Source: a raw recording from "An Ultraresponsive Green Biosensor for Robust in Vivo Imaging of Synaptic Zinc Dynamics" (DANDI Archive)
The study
Many cortical synapses release zinc together with glutamate. The authors express hpGRISZ, a genetically encoded green zinc sensor, in neurons of mouse auditory cortex and test whether it can report sound-evoked synaptic zinc in vivo, by two-photon imaging and by wide-field imaging with a zinc chelator or control infusion.

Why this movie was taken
It is one of several two-photon recordings, from different mice and fields, of responses to sounds of different loudness, without drug. Mouse GRISZ_04 (female, SOM-cre, 72 days old) received AAV9.hsyn-hpGRISZ in the right auditory cortex; excitation 920 nm. Left panel: fluorescence, which brightens with extracellular zinc. Right panel: change from each pixel's median over time (mid-grey none, white +10%, black -10%), spatially smoothed. Broadband sounds of 100 ms come at about 6 s (30 dB), 13 s (80 dB), 20 s (70 dB), 27 s (60 dB), 34 s (50 dB) and 41 s (20 dB). The movie is the mean of 16 repeats, motion-corrected by the authors, about 0.4 s a frame, 0 to 49.52 s; no scale is given. Bleaching is not corrected; abrupt bright and dark patches or bands, also at loud sounds, can be tissue movement. The view may be rotated or mirrored.

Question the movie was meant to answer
Does hpGRISZ fluorescence change after brief sounds, and if so when, where, and does it depend on loudness?

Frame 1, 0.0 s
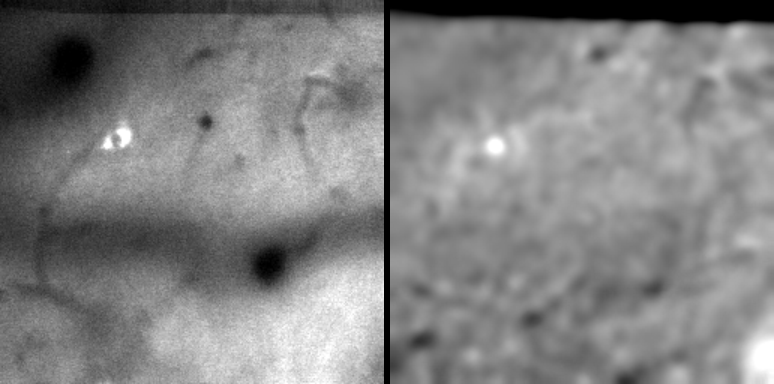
The field is a patch of auditory cortex in which neurons carry hpGRISZ, which senses zinc outside the cell. In zinc-containing cortical synapses, known from other work, the transporter ZnT3 loads zinc into glutamate vesicles. Spiking releases both into the cleft, where zinc tunes glutamate receptors before it is diluted and cleared. A sound that drives these terminals should therefore briefly brighten the sensor, and the six loudness levels test whether that brightening grows with the drive.

The near-continuous fluorescence suggests sensor spread over densely packed dendrites and axons (neuropil), so each region probably reports zinc pooled from many synapses. Blood vessels hold no sensor: thin branching ones, probably capillaries, and round profiles appear dark, while a broad shaded band probably marks a larger vessel above the plane. One compact, very bright structure could be an overexpressing or unhealthy cell, or autofluorescent material.

No sound has yet played, so the tissue is at rest, yet it does not start at its median. The neuropil between the bright structure and the vessel shadow averages about 2.5% above it, and the bright structure and one far corner exceed theirs by more. None of this can be sound-evoked zinc; bleaching or a slightly different tissue position is likelier. Later responses must therefore be judged against the level just before each sound.

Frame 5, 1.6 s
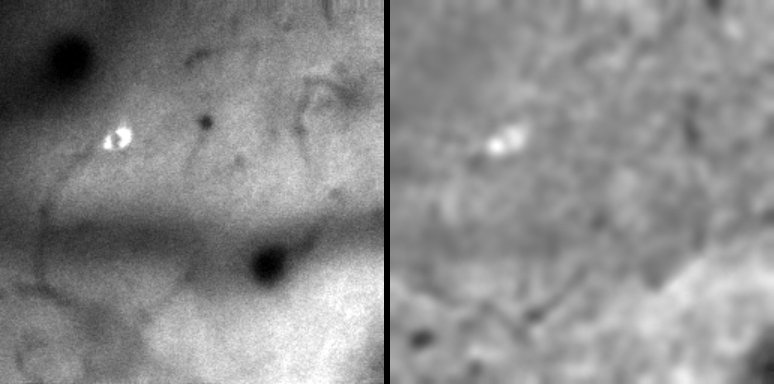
The tissue is still in silence, so the brightening here cannot be a sound response. Over these 1.6 s the neuropil beyond the broad vessel shadow rises from about 1% to 5% above its median, with a sharp front along the vessel's edge, while the far corner swings from excess to deficit and darkens in the fluorescence too. Zinc pooled from many synapses would not be expected to stop at a vessel border or reverse in one corner. More likely, the tissue shifts slightly or the overlying vessel's shadow changes as its calibre or blood content does. Spontaneous zinc release is possible but less likely, because averaging 16 repeats dilutes activity not locked to the trial.

The neuropil on the other side of the vessel does not share the rise: it sinks from about 2.5% to 1.3% above its median, as expected from early bleaching or the same shift. A capillary there shows passing dark outlines, which also suggests small displacements. The compact bright structure remains above its median, compatible with early bleaching. Later responses near the vessel border therefore need caution.

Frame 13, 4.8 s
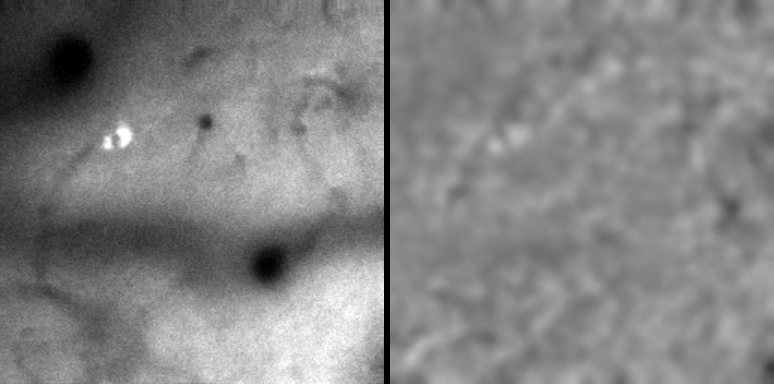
Still in silence, the vessel-border disturbance grows and then dissolves, leaving the cortex near its median about a second before the first sound. The excess along the far edge of the broad vessel shadow peaks at about 9% between 2.4 and 3.2 s, with a thin deficit on its vessel side. It has faded sharply by 4.4 s and is nearly gone at 4.8 s, with most of the corner deficit. The central neuropil takes part: it sits almost 2% above its median until 3.6 s and drops to it by 4.4 s. Swings of 2% over the whole neuropil thus occur without any sound.

Changes that appear and vanish together on both sides of a vessel suggest the tissue moved and then settled back. Synaptic zinc should not follow a vessel's outline. A brief change in vessel calibre, also averaged across repeats, remains possible.

The compact bright structure loses most of its excess unevenly, recovering fully at 3.6 s before falling. This weakens my earlier bleaching explanation and favours small displacement or focus shifts. At 4.8 s some capillaries look fainter, so the focal plane may have shifted slightly.

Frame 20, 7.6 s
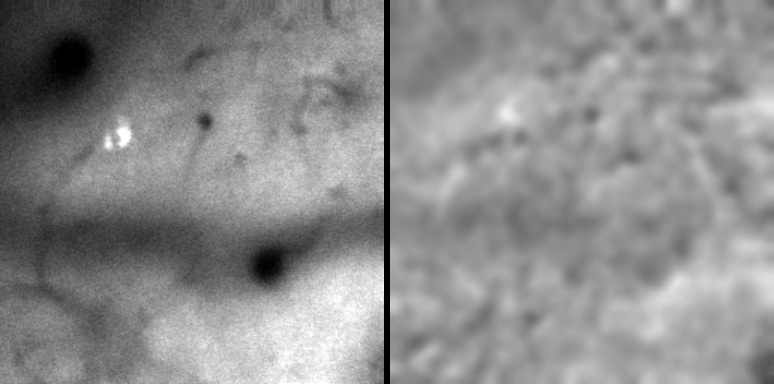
After the 30 dB sound at about 6 s the cortex brightens slightly, but the rise cannot be assigned to zinc. The central neuropil climbs from about 1% above its median at 6.0 s to 2% at 7.6 s, and the neuropil farther from the vessel gains about 1% by 6.8 s. That sign and size would suit zinc pooled from many terminals. However, the climb had begun by 5.6 s, before the sound, the neuropil beyond the vessel border rises with its usual sharp front, from 1.5% to 4%, and the tissue slides slightly in the plane from 6.4 s. A swing of about 2% had already come and gone in silence, so a zinc share of a percent or less can be neither shown nor excluded.

The excess beyond the vessel border had returned by 5.2 s and weakened before strengthening again, so it cannot simply be a response. The compact structure carries a deficit, and by 7.6 s an excess lies beside it; streaks of opposite sign follow nearby capillaries. Such pairing points to displacement or defocus rather than zinc. No abrupt jolt accompanies this quiet sound.

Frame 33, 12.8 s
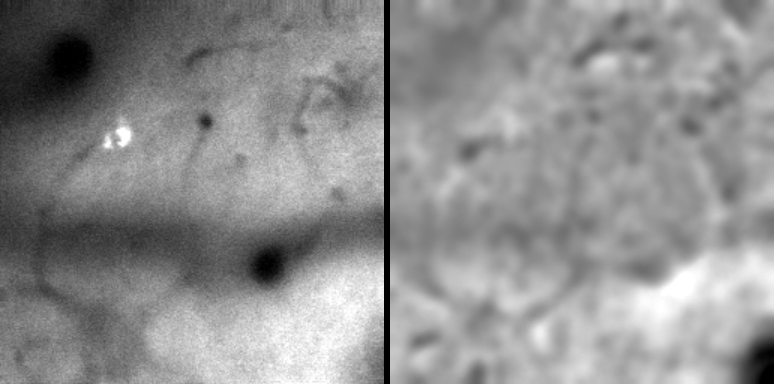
The cortex stays raised through the silent gap after the 30 dB sound, on a plateau that does not look like a zinc response. The central neuropil holds between 1.2% and 2.6% above its median up to 12.8 s, while the far side of the vessel climbs further, mainly between 8.4 and 9.2 s, to about 6% and remains there. Synaptic zinc released by a 100 ms sound should pass sooner: in a wide-field recording of this sensor from the same study, the sound-evoked rise peaks within about a second and is gone about two seconds after the sound. Here the excess also has a sharp front along the vessel, a deficit on the vessel side and a darkened corner, repeating the pattern seen in silence.

Tissue displacement therefore remains the best explanation. By 12.8 s, several capillaries look more distinct and leave thin dark traces in the change signal, suggesting that the focal plane has shifted slightly. A change in vessel calibre could contribute, but cannot easily explain all these structures. The 80 dB sound will thus arrive on a raised and displaced baseline.

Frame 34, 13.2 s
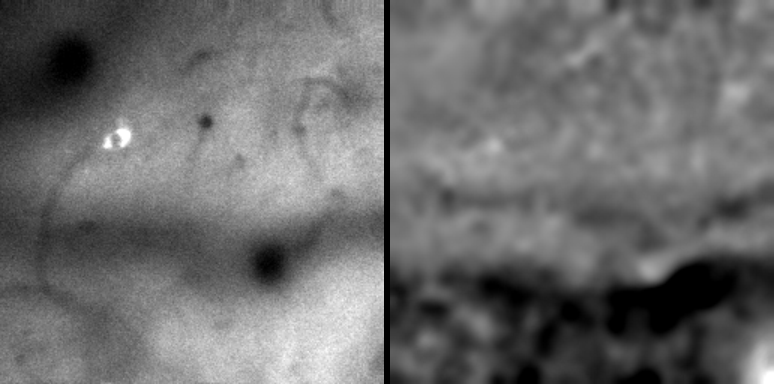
The 80 dB sound at about 13 s coincides with an abrupt displacement of the cortex, and the neuropil dims rather than brightens. Within 0.4 s, the neuropil beyond the broad vessel shadow flips from about 6% above its median to 8% below, deepest along the vessel's edge, while the far corner flips from deficit to excess. The central neuropil falls too, from 2% above to just below its median, so the change is not confined to the vessel border. The swing resembles the one seen in silence with its sign reversed, as expected if the tissue moved the opposite way. The compact bright structure changes from separate patches to an open ring, the capillary beside it becomes a continuous arc, and a capillary on its other side fades, so the imaged plane probably shifted in depth.

Surviving 16-repeat averaging suggests the movement is locked to the sound. In head-fixed mice, sounds of 50–80 dB evoke body movements, some startle-like within 50 ms (PMC9905016). The shadow slides with only slight widening, so dilation would not explain this, and zinc release should brighten the sensor. A zinc rise may be masked or still developing.

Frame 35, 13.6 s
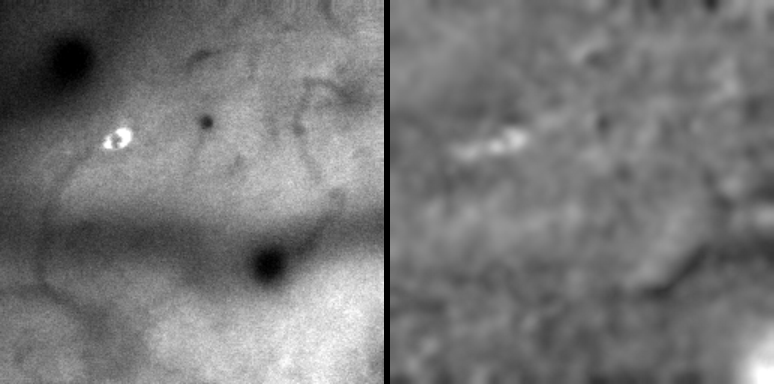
The cortex springs partly back from the 80 dB jolt but stays displaced, and shows no zinc rise about half a second after the sound. Within 0.4 s, most of the deep deficit beyond the broad vessel shadow disappears, from about 8% to 2%, leaving a thin dark line along the vessel's edge. Such a quick fall and rebound suits a brief tissue jerk, probably from a body movement. Vessel dilation and relaxation usually take longer, and the sensor need not have lost zinc at all.

The tissue has not returned to its pre-sound position: it has slid further within the plane, the far corner keeps its strong excess, the vessel-edge line remains, and capillaries near the shadow look more distinct. The compact bright structure now carries a streak of excess, better explained by shift or focus than by zinc release at one spot. The central neuropil does not rebound with the border. It stays just below its median, about 2% lower than before the sound, so any zinc increase there is outweighed by the loss from displacement.

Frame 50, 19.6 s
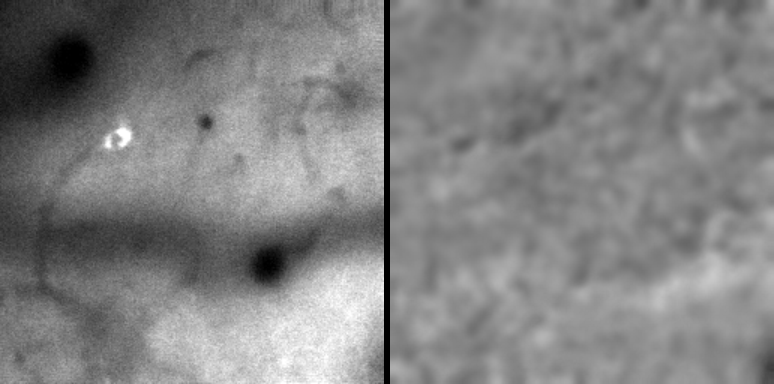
The cortex jerks again after the 80 dB sound before it settles. By 14.0 s the deficit beyond the vessel border has deepened again, next to a paler crescent on the central side, patches of both signs appear around the compact bright structure, and the central neuropil sinks to 1.4% below its median. From 14.4 s all of this eases. The central neuropil is back at its median by 15.6 s and only a thin remnant of the border deficit is left; from 16.8 to 17.6 s nearly all the neuropil lies near its median. Continued body movement probably drives the second shift. A slower vessel dilation could add to the border darkening, but would not explain the scattered opposite changes.

The central neuropil then holds within about 0.4% of its median to 19.2 s, without an overshoot, so no delayed zinc rise emerges. Nor does it regain the raised level it had before the sound, probably because the tissue has settled at a slightly different depth.

By 19.6 s the excess beyond the border and the corner deficit have returned without a new sound, so the 70 dB sound again arrives on a shifting baseline.

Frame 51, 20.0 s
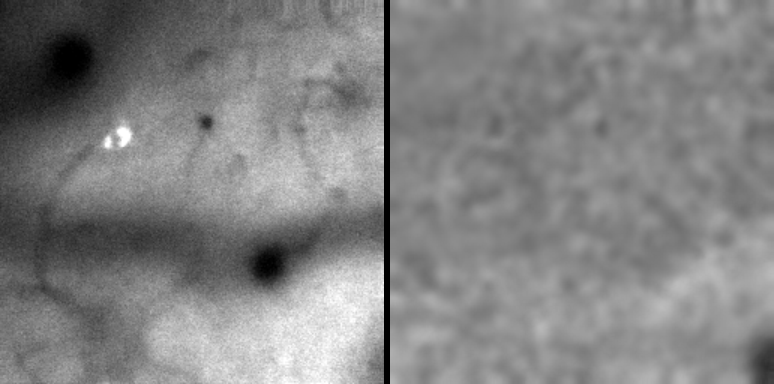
The cortex shows no clear zinc rise at about the time of the 70 dB sound. The neuropil between the compact bright structure and the broad vessel shadow stays near its median, and its darker patches at 19.6 s give way to a similar mottle of weak light and dark spots. The sound is only just due, so this frame may hold little or none of the response.

What changes is mainly the tissue's position. The compact structure goes from an open ring to separate patches, the capillary arc near it blurs, a pale crescent along another capillary disappears, and the far-corner deficit deepens. This reverses several changes seen at the 80 dB sound, so the imaged plane is probably drifting back toward its earlier depth. The excess beyond the vessel border persists but is more diffuse. Unlike at 13.2 s, no deep border deficit appears, so there is no comparable jerk yet.

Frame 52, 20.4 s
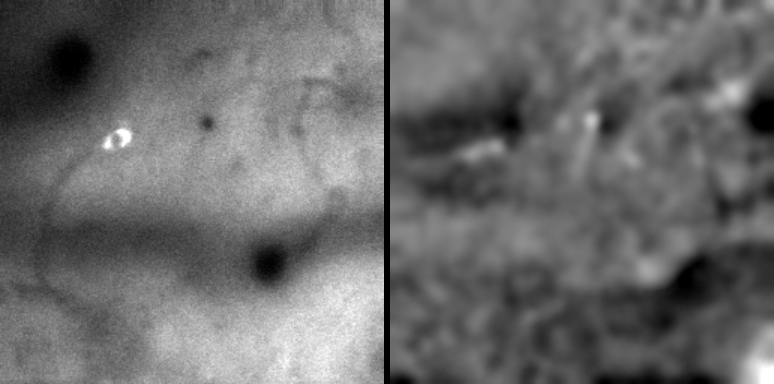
The 70 dB sound is followed by a second abrupt jerk of the cortex, and the neuropil again dims rather than brightens. Within 0.4 s, the neuropil beyond the broad vessel shadow flips from a mild excess to about 5% below its median, deepest along the vessel's edge, while the far corner flips the other way. The central neuropil drops by about 2%, and a dark band crosses the tissue around the compact bright structure, which changes back to an open ring. A small round vessel profile gains a light spot on one side and a dark one on the other, as expected if it slid sideways.

This closely repeats the 80 dB event, somewhat weaker, whereas the 30 dB sound brought no comparable jolt. Loud sounds therefore probably trigger a startle-like body movement, and such movement could itself mimic loudness dependence. Dilation of one vessel would not explain paired changes at separate structures.

A fall shared by the whole neuropil is opposite in sign to zinc release and appears together with the displacement, so loss of focus explains it better. A small zinc rise beneath it is neither shown nor excluded.

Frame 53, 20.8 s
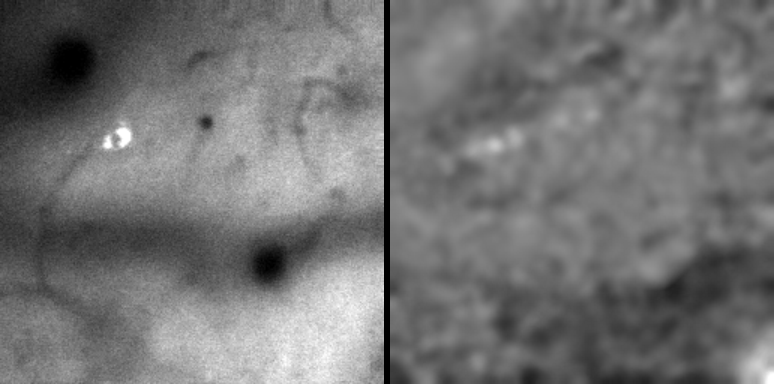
The cortex springs only partly back from the jerk that followed the 70 dB sound, and no zinc rise emerges. Within 0.4 s the dark patches beside the compact bright structure and the light-dark pair at the small round vessel profile almost vanish, as expected if the tissue slid back sideways. The compact structure breaks from an open ring into patches and keeps a streak of excess, much as it did at 13.6 s, so the two loud sounds probably trigger a similar movement.

The return is incomplete. A deficit of about 4% persists beyond the broad vessel shadow, against 5% at its deepest, the far corner keeps its excess, and several capillaries look sharper, suggesting that the imaged depth is still offset. Slow vessel dilation could add to the border deficit.

The central neuropil regains about 1.2%, to just below its median. It comes back toward the level it had before the sound without passing it, so this is recovery from displacement rather than a zinc response. The neuropil farther from the vessel still lies 1% low.

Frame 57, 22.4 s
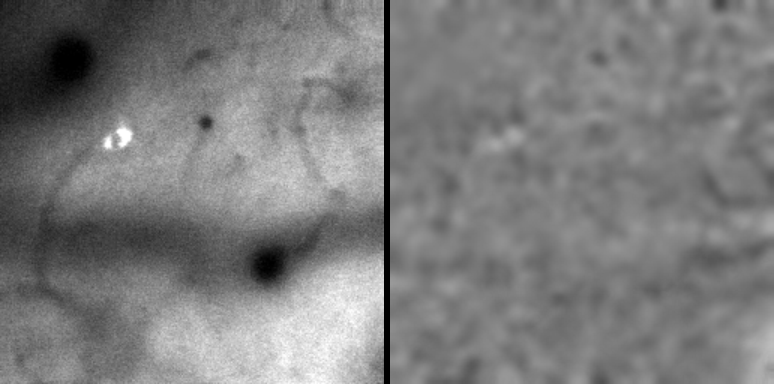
The cortex is nudged once more after the 70 dB sound and then settles. At 21.2 s the deficit beyond the broad vessel shadow deepens slightly into a sharp wedge along the vessel's edge, the central neuropil dips again to 0.8% below its median, and small light and dark patches reappear around the capillaries on the other side. By 21.6–22.0 s the deficit shrinks to a thin line, and at 22.4 s most neuropil lies near its median. The 80 dB sound produced a stronger second displacement and a return within 2–3 s, so the two sequences are alike, supporting a sound-locked body movement, although a slower change in vessel calibre could add to the fading border line.

The central neuropil is more than 1% brighter at 21.6–22.4 s than at 20.4 s, but this only restores it: it stays at or slightly below its median and does not exceed its level before the sound. The streak at the compact bright structure fades with the motion, arguing against local zinc release. This calmer period offers a better window for a slow, small zinc signal, but none stands out.

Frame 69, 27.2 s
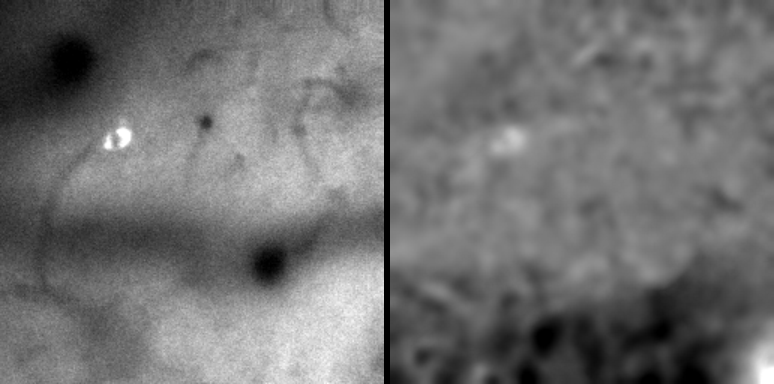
The cortex enjoys a quiet spell, then shifts strongly at the 60 dB sound, without a clear zinc rise. At 23.2 s nearly all the neuropil sits at its median, about 3 s after the 70 dB sound, so no lasting zinc elevation remains visible. In the silence that follows, the far corner brightens and fades, and light-dark pairs appear at the compact bright structure and nearby vessel profiles, as expected from small displacements. A pale patch beside the vessel shadow at 25.6 s is local and brief, so hardly a delayed response.

By 27.2 s a blotchy deficit of about 5% fills the neuropil beyond the vessel edge and the far corner is bright, resembling the jerks at 80 and 70 dB. A border deficit of about 2% already exists at 26.4–26.8 s, but one nearly as large came and went in silence at 18.8 s. The sharp deepening fits the expected time of the sound, so it probably marks the start of another sound-linked jerk. The central neuropil has not yet followed and stays near its median, perhaps because the movement began partway through this frame's scan.

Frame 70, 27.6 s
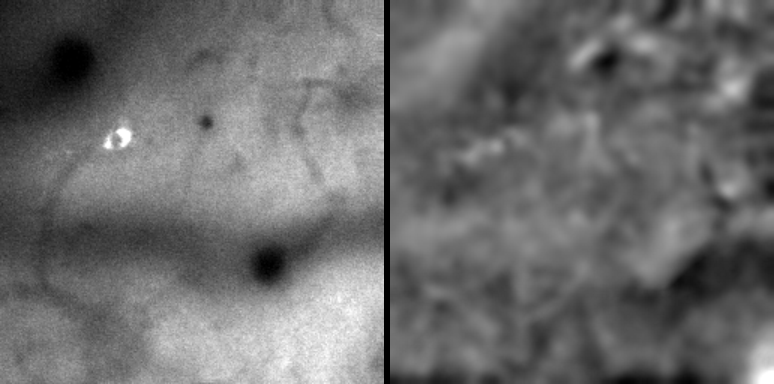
The cortex is jerked as a whole about half a second after the 60 dB sound, and the neuropil dims on both sides of the vessel. Within 0.4 s the central neuropil drops from near its median to 1.7% below, and the neuropil farther from the vessel to 2.5% below. Beyond the broad vessel shadow the blotches fade a little, but the deficit sharpens and deepens along the vessel's edge, beside a paler patch on its central side. Light-dark pairs appear at capillaries across the vessel, and the compact bright structure goes from separate patches to an open ring, as it did just after the 80 and 70 dB sounds.

This completes the jerk that began at 27.2 s. It builds over two frames and is less abrupt than those at 80 and 70 dB, but the tissue ends nearly as far from its baseline. Neither zinc clearance nor dilation of one vessel would produce paired changes at separate structures.

No part of the central neuropil brightens as a whole, and the far-corner excess merely persists, so neither is evidence of zinc release. A small rise could be hidden beneath the dimming.

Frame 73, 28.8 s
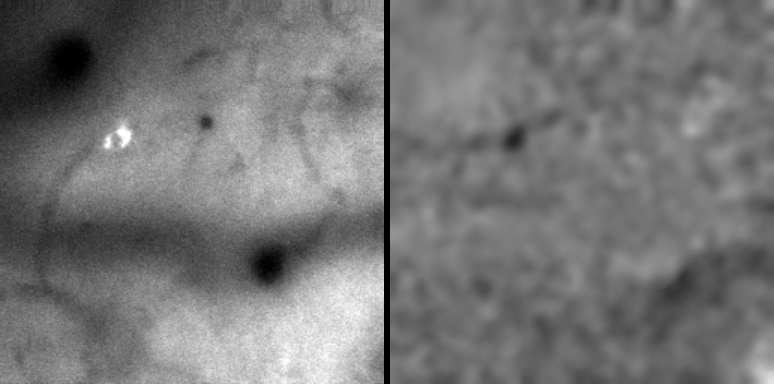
The cortex settles after the 60 dB sound, and no zinc rise emerges over the next second and a half or so. The deficit along the vessel's edge stays sharp to 28.0 s, is still clear at 28.4 s, and fades to a weak smear by 28.8 s. The light-dark pairs at nearby capillaries largely disappear, as expected if the tissue slides back. One pair faintly returns at 28.4 s, but no renewed deficit forms, so the second displacement seen after the 80 and 70 dB sounds is absent. The movement is nevertheless about as large and lasting as theirs.

By 28.8 s the compact bright structure has broken from a ring into patches and carries a deficit with a short dark streak, while a capillary across the field fades. This probably reflects a shift in depth rather than a local zinc fall. The far-corner excess persists, though reduced.

The central neuropil recovers smoothly from its fall, from 1.4% below its median at 28.0 s to 0.7% below at 28.8 s. It approaches its earlier level from beneath and does not pass it. A loudness-graded zinc response remains unshown, although a change of a percent or so could be hidden by this recovery.

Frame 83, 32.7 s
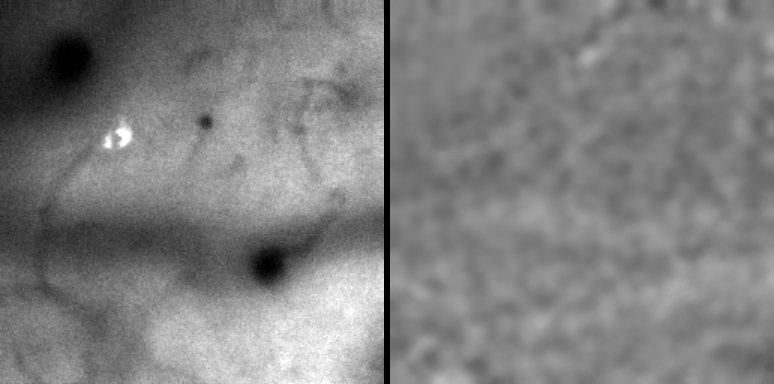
The cortex comes to rest over the 2–6 s after the 60 dB sound, and no delayed zinc rise appears. The deficit beyond the vessel border has almost gone by 29.6 s. Only a faint line at 30.0–30.8 s and a small patch at 31.5 s follow, so weak displacements continue in the silence. The far corner passes from excess to deficit by 31.5–31.9 s, then largely evens out.

The compact bright structure's deficit deepens at 30.0 s, nearly vanishes by 31.5 s and briefly returns faintly, while the surrounding neuropil stays near its median. Such an isolated fluctuation fits small focus shifts rather than zinc.

By 32.7 s several capillaries look distinct although the change signal is almost flat. Sharp capillaries alone therefore do not show an offset depth, as I suggested earlier; this may be close to the tissue's usual position. The faint paleness beyond the vessel is within flicker. The 50 dB sound should meet one of the steadier baselines so far, if this calm lasts.

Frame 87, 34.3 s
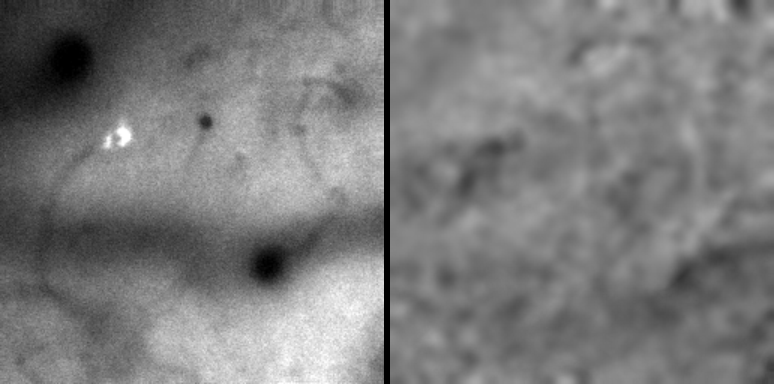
The 50 dB sound at about 34 s meets a mostly calm cortex, and the first frame after it shows a weaker jerk rather than a zinc rise. In the silence beforehand the far corner is disturbed, with a deficit that peaks near 33.5 s and weakens by 33.9 s, and the tissue beyond the vessel is only slightly raised. Within the next 0.4 s, the neuropil beyond the broad vessel shadow darkens along the vessel's edge, beside a pale band on the central side. Dark streaks appear at the compact bright structure and its capillary, and a thin pale line follows another capillary as several capillaries blur. Simultaneous changes at separate structures suggest displacement and a slight depth shift, rather than zinc loss or dilation of one vessel.

The border deficit, about 3%, is less than half as deep as after the 80, 70 and 60 dB sounds, so movement may itself scale with loudness. The loud sounds always come in the same falling order, however, so habituation could weaken the jerk as well. The central neuropil dips by less than half a percent, without the fall of 1.5–2% seen after the louder sounds, and without shared brightening.

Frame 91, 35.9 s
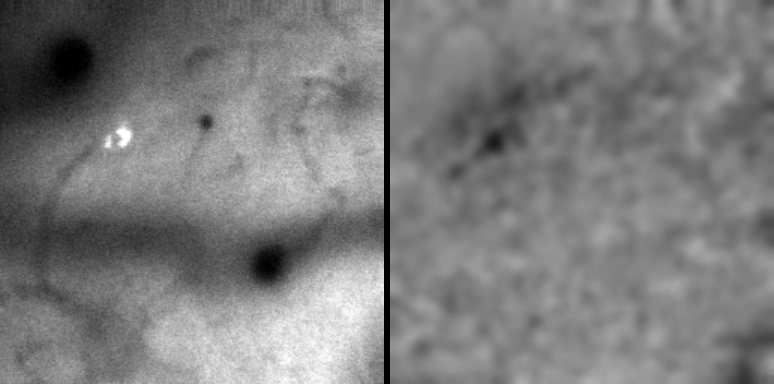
The cortex springs back from the 50 dB jerk within about 0.4 s, and no zinc rise appears behind it. By 34.7 s the deficit along the broad vessel's edge has nearly gone, and it does not return by 35.9 s. The second jerk seen after the 80 and 70 dB sounds is therefore missing, which supports a smaller, shorter movement here. The central neuropil rises by no more than about 0.3% above its level before the sound, which is within its flicker. In this quieter window a pooled zinc rise approaching 1% should have been visible.

A slower change follows. From 34.7 to 35.9 s, a deficit deepens at the compact bright structure and spreads into a patchy dark band along the margin of the shaded area around the large round vessel, while the neuropil farther along that side lies almost 1% low. Its gradual growth over about a second differs from the abrupt jerks. Slow drift in depth is the likeliest cause. Dilation of that vessel is not supported, since its dark profile keeps its area within about 2%; a local zinc fall is also less likely. The far corner shifts from brief excess toward deficit, so some displacement probably contributes.

